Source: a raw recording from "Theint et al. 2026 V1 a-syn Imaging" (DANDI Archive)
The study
Lewy body dementias involve alpha-synuclein aggregates in cortical neurons and impaired visual perception. The authors inject primary visual cortex (V1) of Thy1-jRGECO1a mice with alpha-synuclein pre-formed fibrils, which seed aggregates, or a control solution, and image the awake mice through a cranial window over the following months.

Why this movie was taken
It is one of many recordings of spontaneous or visually evoked activity, made to compare treatments and times; it was not chosen for what it shows. Mouse 904, awake and head-fixed before a black screen, 5 months after injection; fibrils or control is not stated. Two-photon imaging of upper-layer V1. jRGECO1a brightens when neurons and their processes fire; it does not report aggregates. Left: fluorescence. Right: the same field as dF/F above each pixel's 30th percentile in this clip, black 0% to white +84%; faint flickering grain is photon noise. The 59.6 s excerpt is raw frames 993-1592 of 3000 (10 Hz), four averaged per frame, 0.4 s apart, so faster events blur. Pixels 1.1 µm, each panel about 0.4 mm wide. Frames were aligned and smoothed; motion in depth and bleaching are uncorrected. Contrast is set per movie; orientation may be changed.

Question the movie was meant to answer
How does cortical alpha-synuclein pathology affect the spontaneous activity of V1 neurons, if at all?

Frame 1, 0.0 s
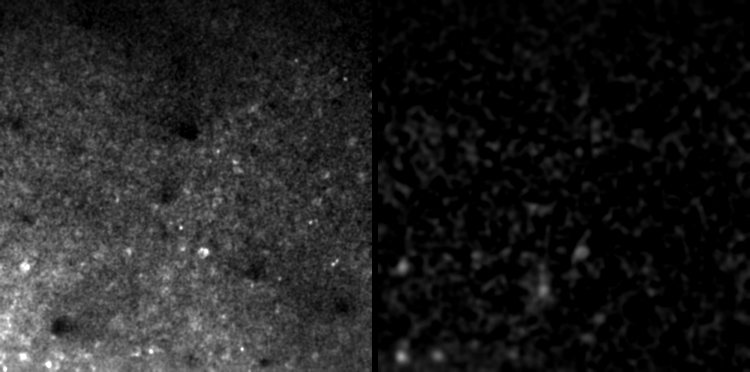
This is a patch of upper-layer primary visual cortex, where pyramidal neurons sit in a dense felt of dendrites and axons, the neuropil. Firing opens voltage-gated calcium channels, and the calcium that enters brightens jRGECO1a. The neuropil supplies the diffuse glow, and unlabelled blood vessels probably leave the dark gaps. The tiny steady puncta may be processes cut in cross-section or indicator trapped in lysosomes, as reported for jRGECO1a elsewhere.

With only a black screen to see, V1 still generates spontaneous activity through recurrent connections, thalamic input and arousal. Alpha-synuclein normally works at presynaptic terminals; fibrils can template its aggregation, which could alter release, excitability or cell survival. The experiment asks whether that changes spontaneous firing. Neither aggregates nor this mouse's treatment can be read from the image.

At this moment the network is mostly quiet. A handful of roughly soma-sized spots stand modestly above baseline, clustered in the brighter part of the tissue, and one carries a faint streak that may be a dendrite of the same cell. The surrounding neuropil shows only noise-like grain, so there is no widespread synchronous event. One frame cannot tell whether these cells are starting to fire or their calcium is decaying from earlier spikes.

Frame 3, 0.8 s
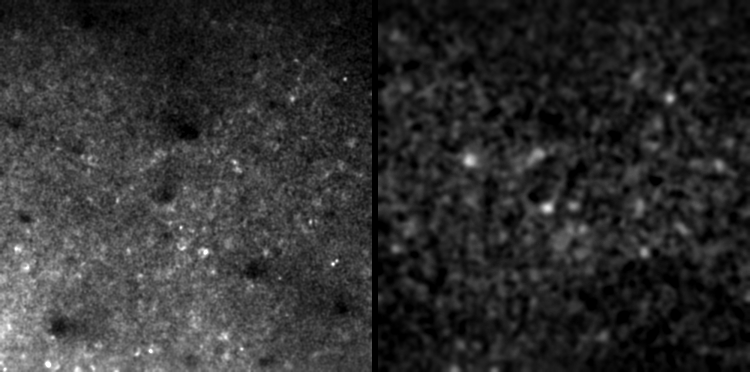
Activity passes from one sparse set of neurons to another, with no single ensemble staying on. The modestly bright cells of the first frame have largely faded, one soma near the edge of the field brightens at 0.4 s and is dim again by now, and several separate soma-sized spots stand out in the central tissue. Brief spontaneous firing in different pyramidal cells, driven by weakly shared input, could produce this. The neuropil has also risen by about 10% since the first frame across much of the field, probably from dendritic and axonal activity; elsewhere in V1 such neuropil changes are coherent over at least 200 µm (PMC5519560).

The edge cell's loss within 0.4 s fits calcium clearance, because in Thy1-jRGECO1a V1 neurons the signal halves in about 0.11 to 0.18 s (PMC6181368). Depth movement is a weaker alternative, even for the spot beside a probable vessel: the steady puncta and the vessels keep their contrast. The shared timing of the new cells and the neuropil may therefore reflect a short pulse of common input, though one frame cannot show this.

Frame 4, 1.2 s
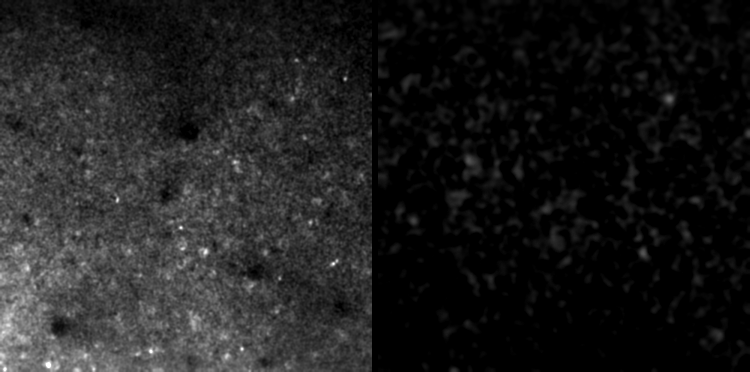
The brief pulse of activity ends here, in the neuropil and in the somata together. The neuropil falls by about a tenth within 0.4 s, to slightly below its usual level, and the several bright somata of 0.8 s drop to faint spots, including the one beside the probable vessel. A loss of shared synaptic input followed by calcium clearance explains both, since the indicator can lose most of its signal in one such step. Depth movement is a poorer explanation, because the steady puncta stay equally sharp and the vessels keep their contrast.

Three soma-sized spots persist in place at lower brightness: one toward the field's edge and two flanking the central tissue. They probably are neurons that fired briefly and are now clearing calcium through pumps and exchangers. Their joint rise and fall with the neuropil suggests weakly shared drive rather than a tightly locked ensemble.

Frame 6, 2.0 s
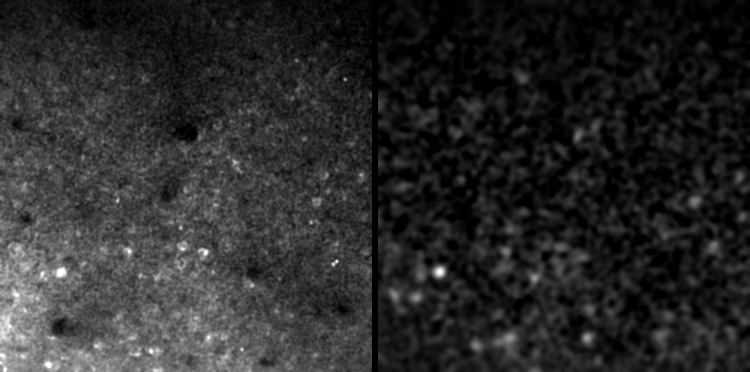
Two neurons give clear evidence of spontaneous firing, staggered rather than simultaneous. On the far side of the field, one soma brightened at 1.6 s and is already dimmer now, as expected if calcium is being cleared after a brief burst. A second soma, in the brighter tissue, was faintly up at 1.6 s and is now the strongest signal, probably from further spikes adding calcium faster than it is removed.

The neuropil has risen again since 1.6 s, by about 8%, and several weaker spots appear with it in the brighter tissue. The steady puncta are as sharp as before, so this is better read as a modest rise in dendritic and axonal activity, with a few somata recruited, than as a change of depth. Weak input shared across the patch could raise the neuropil while only a few cells reach strong firing.

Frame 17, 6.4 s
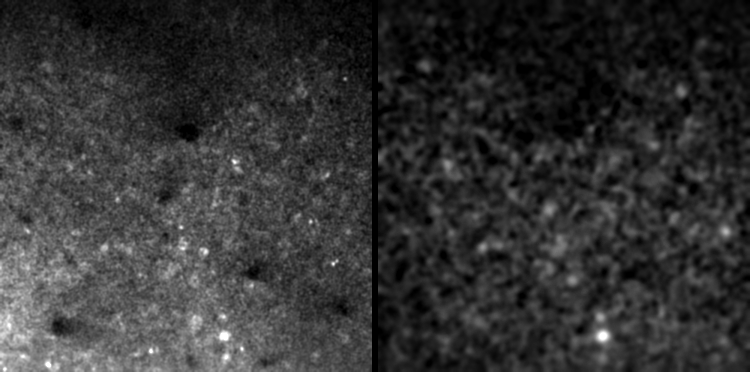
Spontaneous activity stays sparse but includes a small joint event. At 4.4 s two somata on the far side of the field reach strong signal together, with two weaker neighbours, and the neuropil lifts slightly; one of the pair was already rising at 4.0 s. All are dim or gone by 4.8 s. Local shared input probably brought these neighbours to fire within the same fraction of a second, and calcium was then cleared. A central pyramidal cell rises separately, faintly at 3.6 s and more at 4.0 s, and is near baseline by 4.8 s. The strong cell of 2.0 s halved by 2.4 s and was near baseline at 2.8 s, as clearance predicts.

Now a soma near the edge of the bright tissue dominates, silent until this frame. A small spot beside it peaked at 5.2 s, faded, and is raised again, so it is probably another cell or a process firing on its own schedule. The neuropil has risen about 10% across most of the field while the puncta stay sharp, so a pulse of shared input or arousal is the likeliest cause.

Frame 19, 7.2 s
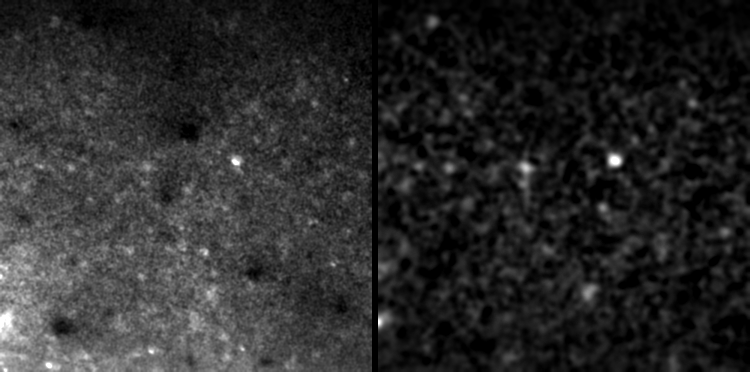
The network pulse that began at 6.4 s peaks at 6.8 s and has about halved by now. At 6.8 s the neuropil stands about 16% above its usual level across the field, with the puncta still sharp, and several scattered somata are bright at once: the one that dominated at 6.4 s, one by the far edge, and two more toward the opposite side. This is the strongest sign so far of shared input or arousal reaching the whole patch.

By 7.2 s the dominant soma of 6.4 s has gone and the others are dimmer, as calcium clearance would predict. The tissue also moves at this moment: the steady puncta blur and lose about a quarter of their contrast, so small changes now are unreliable. The strongest remaining spot, on a compact structure in the central tissue, was already bright at 6.8 s before the movement, which favours firing over a change of focus. A fainter spot with a thin streak, probably a soma and its dendrite, was also raised at 6.8 s.

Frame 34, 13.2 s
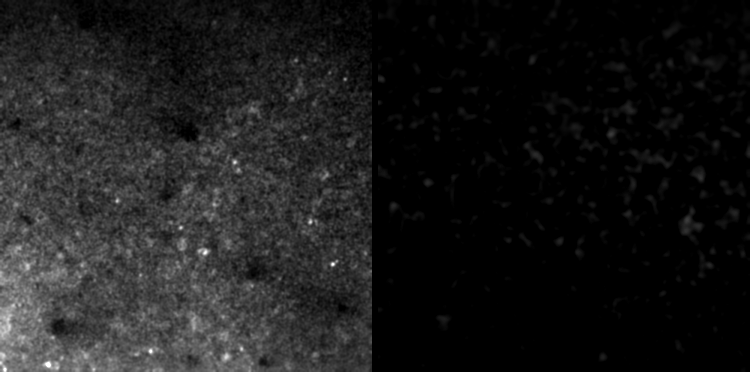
Spontaneous firing moves between single neurons, and then the whole patch falls quiet. Two neighbouring pyramidal somata in the central tissue peak at different times, one at 7.6 to 8.0 s and the other at 9.2 s, and the first more weakly again at 11.2 s, which argues against locked local drive. Another soma, in the brighter tissue, is strong at 8.4 and 8.8 s. A cell near the far edge fires twice: it peaks at 10.0 s, is back at baseline by 10.8 s, peaks again at 11.2 s and dims at once, as spiking and then clearance would predict.

The neuropil swells at 11.2 to 12.0 s and then sinks to about 8% below its usual level at 13.2 s, and from 12.4 s hardly any soma stands out. The steady puncta lose little contrast, so focus loss, or shading by overlying vessels, which should dim puncta equally, explains this poorly. Somata and neuropil going quiet together more probably marks a short withdrawal of shared input.

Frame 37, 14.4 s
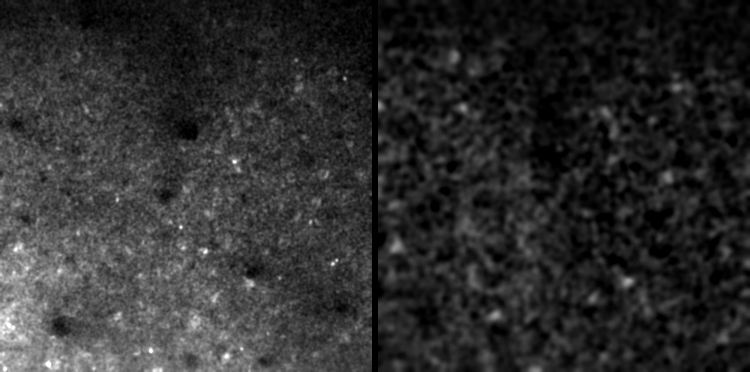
The patch comes out of its quiet spell within about a second, and neuropil and somata return together. At 13.6 s the brightest tissue is still below baseline; at 14.0 s diffuse signal is recovering, and by 14.4 s it is above its usual level almost everywhere. The steady puncta change little in contrast while this happens, so renewed synaptic input or arousal explains the recovery better than tissue returning to focus. The quick reversal also rules out bleaching.

Two soma-sized spots in the brighter tissue stand out by 14.0 s, while the surrounding neuropil is still low, and stay in place at 14.4 s, so these cells probably began firing before the general rise. A third, bordering a vessel, and a fourth near the field's edge stand out only at 14.4 s, with that rise, and may have been recruited by the same input. The signal is modest in all of them, so tight synchrony is not shown.

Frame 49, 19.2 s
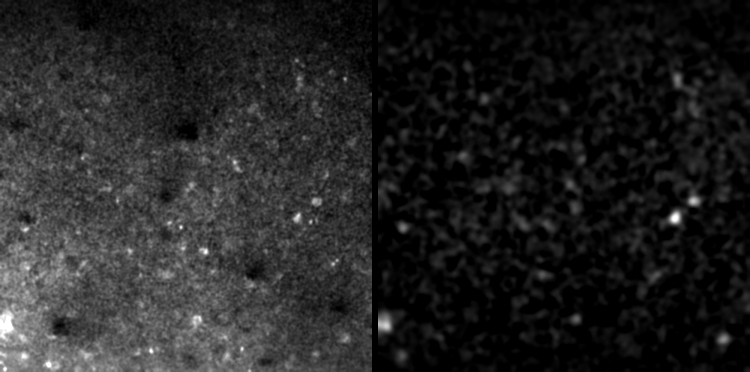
A small local group of pyramidal neurons probably fires together here, the best such evidence so far. Three somata in the brightest tissue are weakly raised at 15.2 to 15.6 s and near baseline at 16.0 s. One is strong at 16.4 s with a second rising, and all three are strong at 16.8 s while the neuropil stays low. Two are dimmer in place at 17.2 s and all are near baseline by 17.6 s, the decline expected from calcium clearance. The staggered onsets fit spikes driven by shared local input rather than a single synchronous volley, and puncta stay sharp throughout. Only one of the three is bright at 18.8 and 19.2 s, so the group is not locked together.

The vessel-bordering cell of 14.4 s fires again, rising at 17.6 s and peaking at 18.0 s before fading at 18.4 s, and a far-edge soma is strong over the same interval. Activity has now moved to two adjacent somata on the opposite side. One of them was active at 1.6 and 3.6 s, and with no sign of tissue movement a brief joint burst is plausible.

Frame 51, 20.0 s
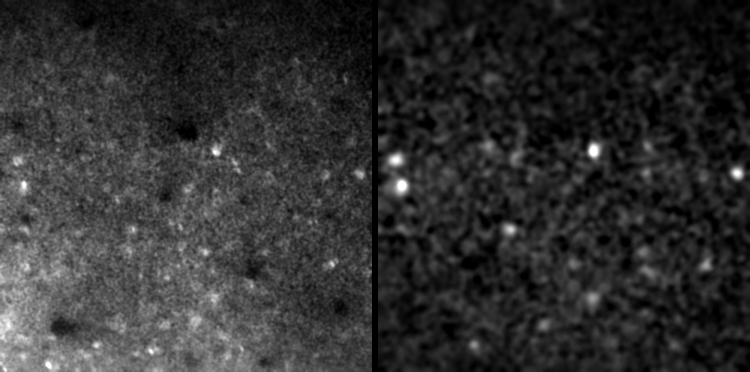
Activity passes to a new, scattered set of neurons, and at least two probably began firing before the tissue moved. One soma near the central vessel and another by the far edge are already raised at 19.6 s, while the tissue is still steady, and both are strong at 20.0 s. Spikes adding calcium faster than it is cleared would fit.

Two other cells finish first. A ring-shaped pyramidal soma in the brighter tissue rises from 19.2 to 19.6 s and is near baseline at 20.0 s, though its body remains visible, and a soma beside a small vessel at the field's edge follows the same course. The adjacent pair of 19.2 s has more than halved in its brighter member by 19.6 s. All three falls are what calcium clearance predicts.

By 20.0 s the tissue is moving: steady puncta smear and lose some contrast. The neuropil also rises broadly, which smearing alone would not produce, so shared input or arousal probably contributes. Two neighbouring somata near one edge appear only now and are very bright; a joint burst is likely, but the movement leaves their size uncertain.

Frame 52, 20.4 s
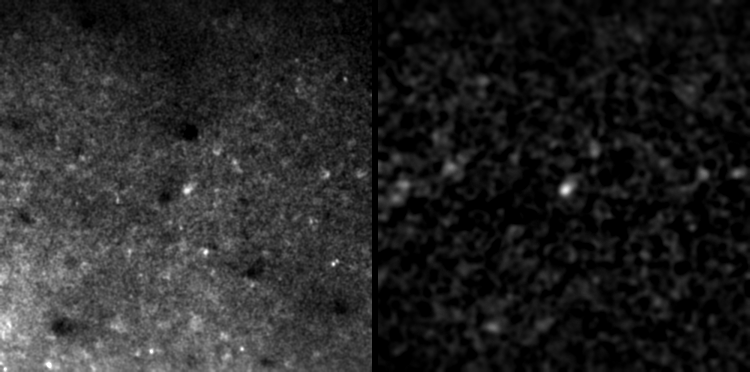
The burst of 20.0 s is over, and calcium is being cleared from the cells that took part. The two neighbouring somata near one edge, the soma near the central vessel and the one by the far edge all lose well over half of their signal within 0.4 s but remain faintly visible in place. That is the fall expected when spiking stops, since jRGECO1a in Thy1 mice halves within about 0.2 s. The neuropil drops with them, which suggests that a brief pulse of shared input has ended.

The tissue has not fully settled: steady puncta are still slightly smeared, so the size of the 20.0 s peaks remains uncertain, but refocusing cannot account for this fall.

One soma in the central tissue now dominates, with a short extension that may be the base of a dendrite. It was near baseline at 20.0 s, so it starts as the others stop. A separate burst is the likeliest reading, and firing here again passes from cell to cell.

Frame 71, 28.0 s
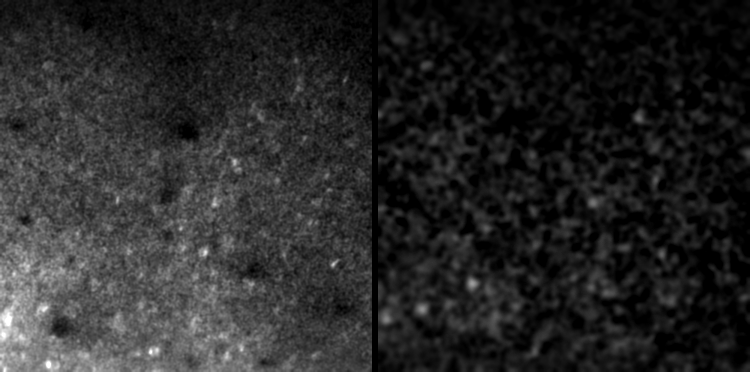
One pyramidal neuron near the edge of the brightest tissue fires two separate strong bursts, the clearest repeated activity so far. Its soma is at the top of the dF/F range around 21.2 to 21.6 s, near baseline at 22.4 to 24.8 s, and at the top again from 25.2 to 26.0 s, then gone by 26.4 s. It is also one of the three neighbours that fired at 16.8 s. With an indicator this fast, about a second at high signal means continued spiking, not slow clearance.

Other cells take separate turns: one by the far edge at 22.8 and 23.6 s, one in the brightest tissue at 23.2 s, a central structure visible even when inactive at 24.0 s, and another soma on the opposite side at 25.2 s. The far-edge cell and one other cell active at 22.8 to 23.2 s return at 26.8 s. This looks like sparse, recurring single-cell firing. The tissue moves at 22.8 to 23.6 s, so brightness then is approximate.

Two somata fire at 27.6 s, and by 28.0 s both are dimmer in place. Puncta smear again at 28.0 s, so weak signals may be missed.

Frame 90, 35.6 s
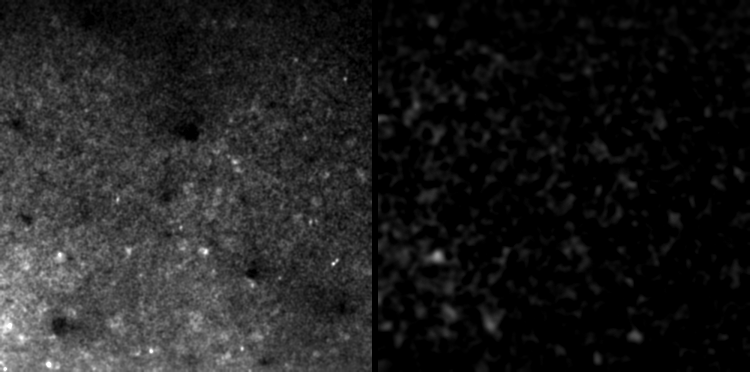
Firing resumes after a real lull, again in changing sets of neurons. At 29.2 s the neuropil is about 7% below its usual level and no soma stands out. Puncta, smeared at 28.4 s, are sharp again, but focus does not explain the quiet, because equally sharp frames are usually brighter. A short drop in shared input is more likely.

At 32.0 s several scattered somata brighten with the tissue steady. The strongest spot lies on the compact central structure that also brightened at 7.2 and 24.0 s, so it is probably a cell that fires repeatedly. Others follow at 32.4 s, including the far-edge cell of 22.8 s.

At 34.0 s a soma on the far side fires strongly and has halved by 34.4 s, when about five separate somata are modestly raised. Activity is therefore staggered within this set. One of them, in the brighter tissue, stays raised from 34.0 to 35.2 s, which needs repeated spiking, and is at baseline by 35.6 s. A different soma in the brighter tissue is the main one active now, and the opposite side is quiet.

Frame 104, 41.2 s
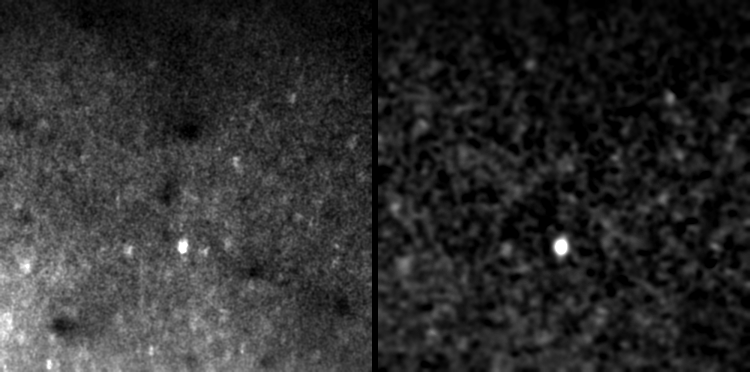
Sparse firing keeps passing between neurons, and one central soma then gives one of the strongest signals so far. A soma beside the central vessel is at or near the top of the dF/F range at 36.0 and 36.4 s and gone by 36.8 s. The twice-bursting cell at the edge of the bright tissue is modestly raised with it, as is the vessel-bordering cell of 18.0 s at 36.0 s. The far-edge cell fires strongly at 37.2 s, a different group in the brightest tissue follows at 37.6 s, and a soma on the far side rises at 38.4 s, peaks at 38.8 s and dims by 39.2 s.

At 40.8 s three or four scattered somata are active together, the strongest on the far side. By 41.2 s they have dimmed, and one central soma, the cell that fired at 7.6 s, reaches the top of the range. Strong spiking since 40.8 s would fit. The tissue is moving sharply at this moment: steady puncta smear into streaks and lose more than half their contrast, so the cell's shape and size are distorted. The neuropil rises with the movement, which would fit arousal accompanying a body movement, though depth displacement could add to it.

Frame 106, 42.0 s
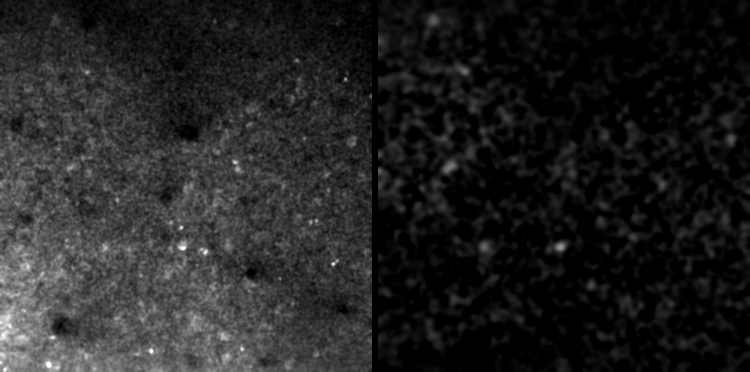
The central cell's burst ends as the tissue settles. Its soma is still at the top of the dF/F range at 41.6 s, so it probably kept spiking, and by 42.0 s it has dropped to a fainter spot in the same place. A fall of this size in 0.4 s fits clearance with an indicator that halves within about 0.2 s. The tissue movement also ends in this step, with smeared puncta becoming sharp again, so the size of the 41.2 s peak remains a poor guide to spike number. The cell body stays visible at the site at rest.

A second soma, the recurrent far-edge cell, brightens only at 41.6 s and is dim by 42.0 s. Its later onset suggests separate firing.

The neuropil, highest at 41.6 s, falls by about a tenth as the movement stops. A pulse of arousal or shared input that accompanied a body movement would explain both, but the displacement itself could have contributed, and body movement was not recorded here.

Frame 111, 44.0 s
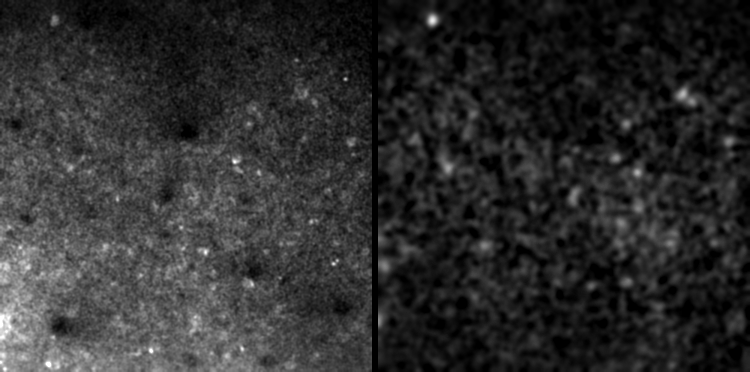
The neuropil sinks further and then recovers in steps, while individual neurons fire at different times. At 42.4 s almost the whole field is below its usual level and no soma stands out; diffuse signal returns from 42.8 s and is broadly raised by 44.0 s. The steady puncta change little from 42.0 s onward, so a gradual return of synaptic input is the better explanation. The central cell of 41.6 s has faded to rest by 42.4 s.

The best-resolved burst is in a soma near one edge: faint at 42.8 s, strong at 43.2 s, dimmer in place at 43.6 s and gone by 44.0 s, against the neuropil's rise. Calcium entry and then clearance would fit. One weaker soma peaks at 43.2 s and another at 43.6 s, each fading within 0.4 s, as brief firing should with this fast indicator. By 44.0 s a far-edge soma that was also active at 6.8, 12.0 and 23.6 s dominates, and another is newly bright on the opposite side. They rise with the neuropil, so common input may have recruited them.

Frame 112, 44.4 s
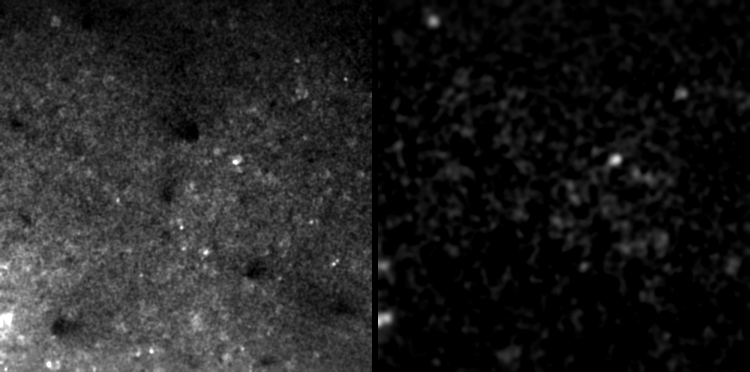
The neuropil's rise ends after a single step, while a few neurons go on firing. Diffuse signal drops by about 8% within 0.4 s, most completely in the brighter tissue, yet the steady puncta and vessels keep their contrast, so a loss of shared input explains this better than a depth shift.

The far-edge soma dims but stays in place, which fits calcium clearance after its burst at 44.0 s, and a second soma near another edge fades in the same way. Most of the other weak spots disappear with the neuropil.

Two sites move the other way. The strongest signal now lies on the compact central structure that also brightened at 7.2, 24.0 and 32.0 s. Because nearby puncta do not sharpen, renewed spiking is more likely than refocusing. A spot at the margin of the brightest tissue was already raised at 44.0 s and is brighter now. These cells therefore fire as general input falls, which shows how loosely single neurons follow the neuropil.

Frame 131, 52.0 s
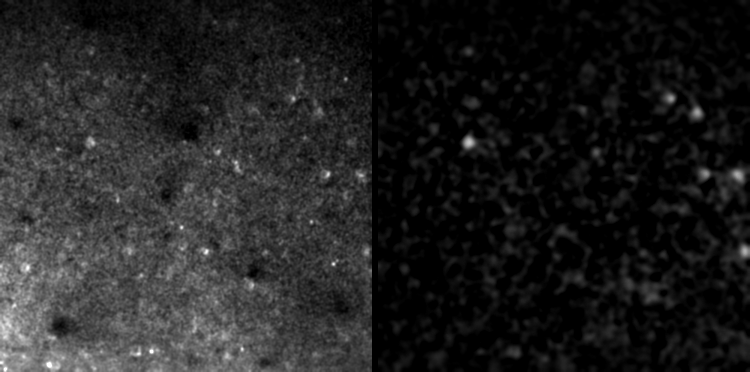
The patch passes through its deepest quiet of the clip, and then several neurons fire together. From 46.0 to 46.8 s the neuropil lies up to 12% below its usual level and no soma stands out, although the puncta are sharp at the lowest point, so input really seems to have fallen. At 47.2 s a soma near the central vessel leads the recovery, and at 47.6 s at least five scattered somata are strongly active at once while the neuropil is only back to normal. A brief rebound of shared input is plausible.

The strongest is the cell that burst at 16.8, 21.6 and 25.6 s. It stays at the top of the dF/F range from 47.6 to 49.2 s, is dimmer at 49.6 s and at baseline by 50.0 s. An indicator that halves within 0.2 s could not hold that level by slow clearance, so the neuron probably spiked for about two seconds.

A far-edge soma fires with it at 47.6 to 48.0 s, again at 49.2 s and again now. Two others are strong at 51.2 to 51.6 s, one of them still raised at 52.0 s, so joint firing gives way to staggered turns.

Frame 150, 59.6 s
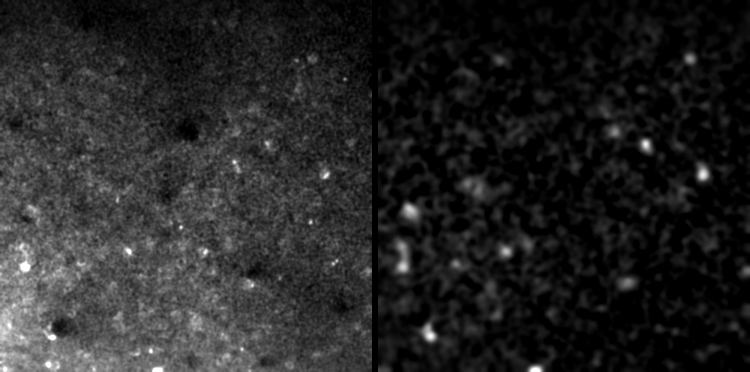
Sparse firing keeps moving between neurons, and the clip ends with the largest group of strongly active cells in it. One soma in the brighter tissue, also active at 34.4 and 40.8 s, fires in repeated bouts: strong at 54.4 to 54.8 s, faint at 56.0 s, strong at 56.8 s, lost at 57.2 s, and strong again from 58.4 to 59.2 s. A cell active at 52.8 and 53.2 s is quiet by 54.0 s, arguing against locked local drive. At 54.8 s several scattered cells are strong together, including the vessel-bordering cell of 18.0 s, and a ring-shaped far-edge soma stands out at 56.0 s while the neuropil is low.

At 59.2 and 59.6 s about eight somata are clearly active, among them the neuron that burst at 47.6 s. Some decline between the two frames while others rise. Puncta stay sharp and the neuropil is near its usual level, so tissue movement does not explain their joint appearance; weakly shared drive may. No sustained network-wide rise or silence is evident, and this clip alone cannot show whether fibrils altered firing.

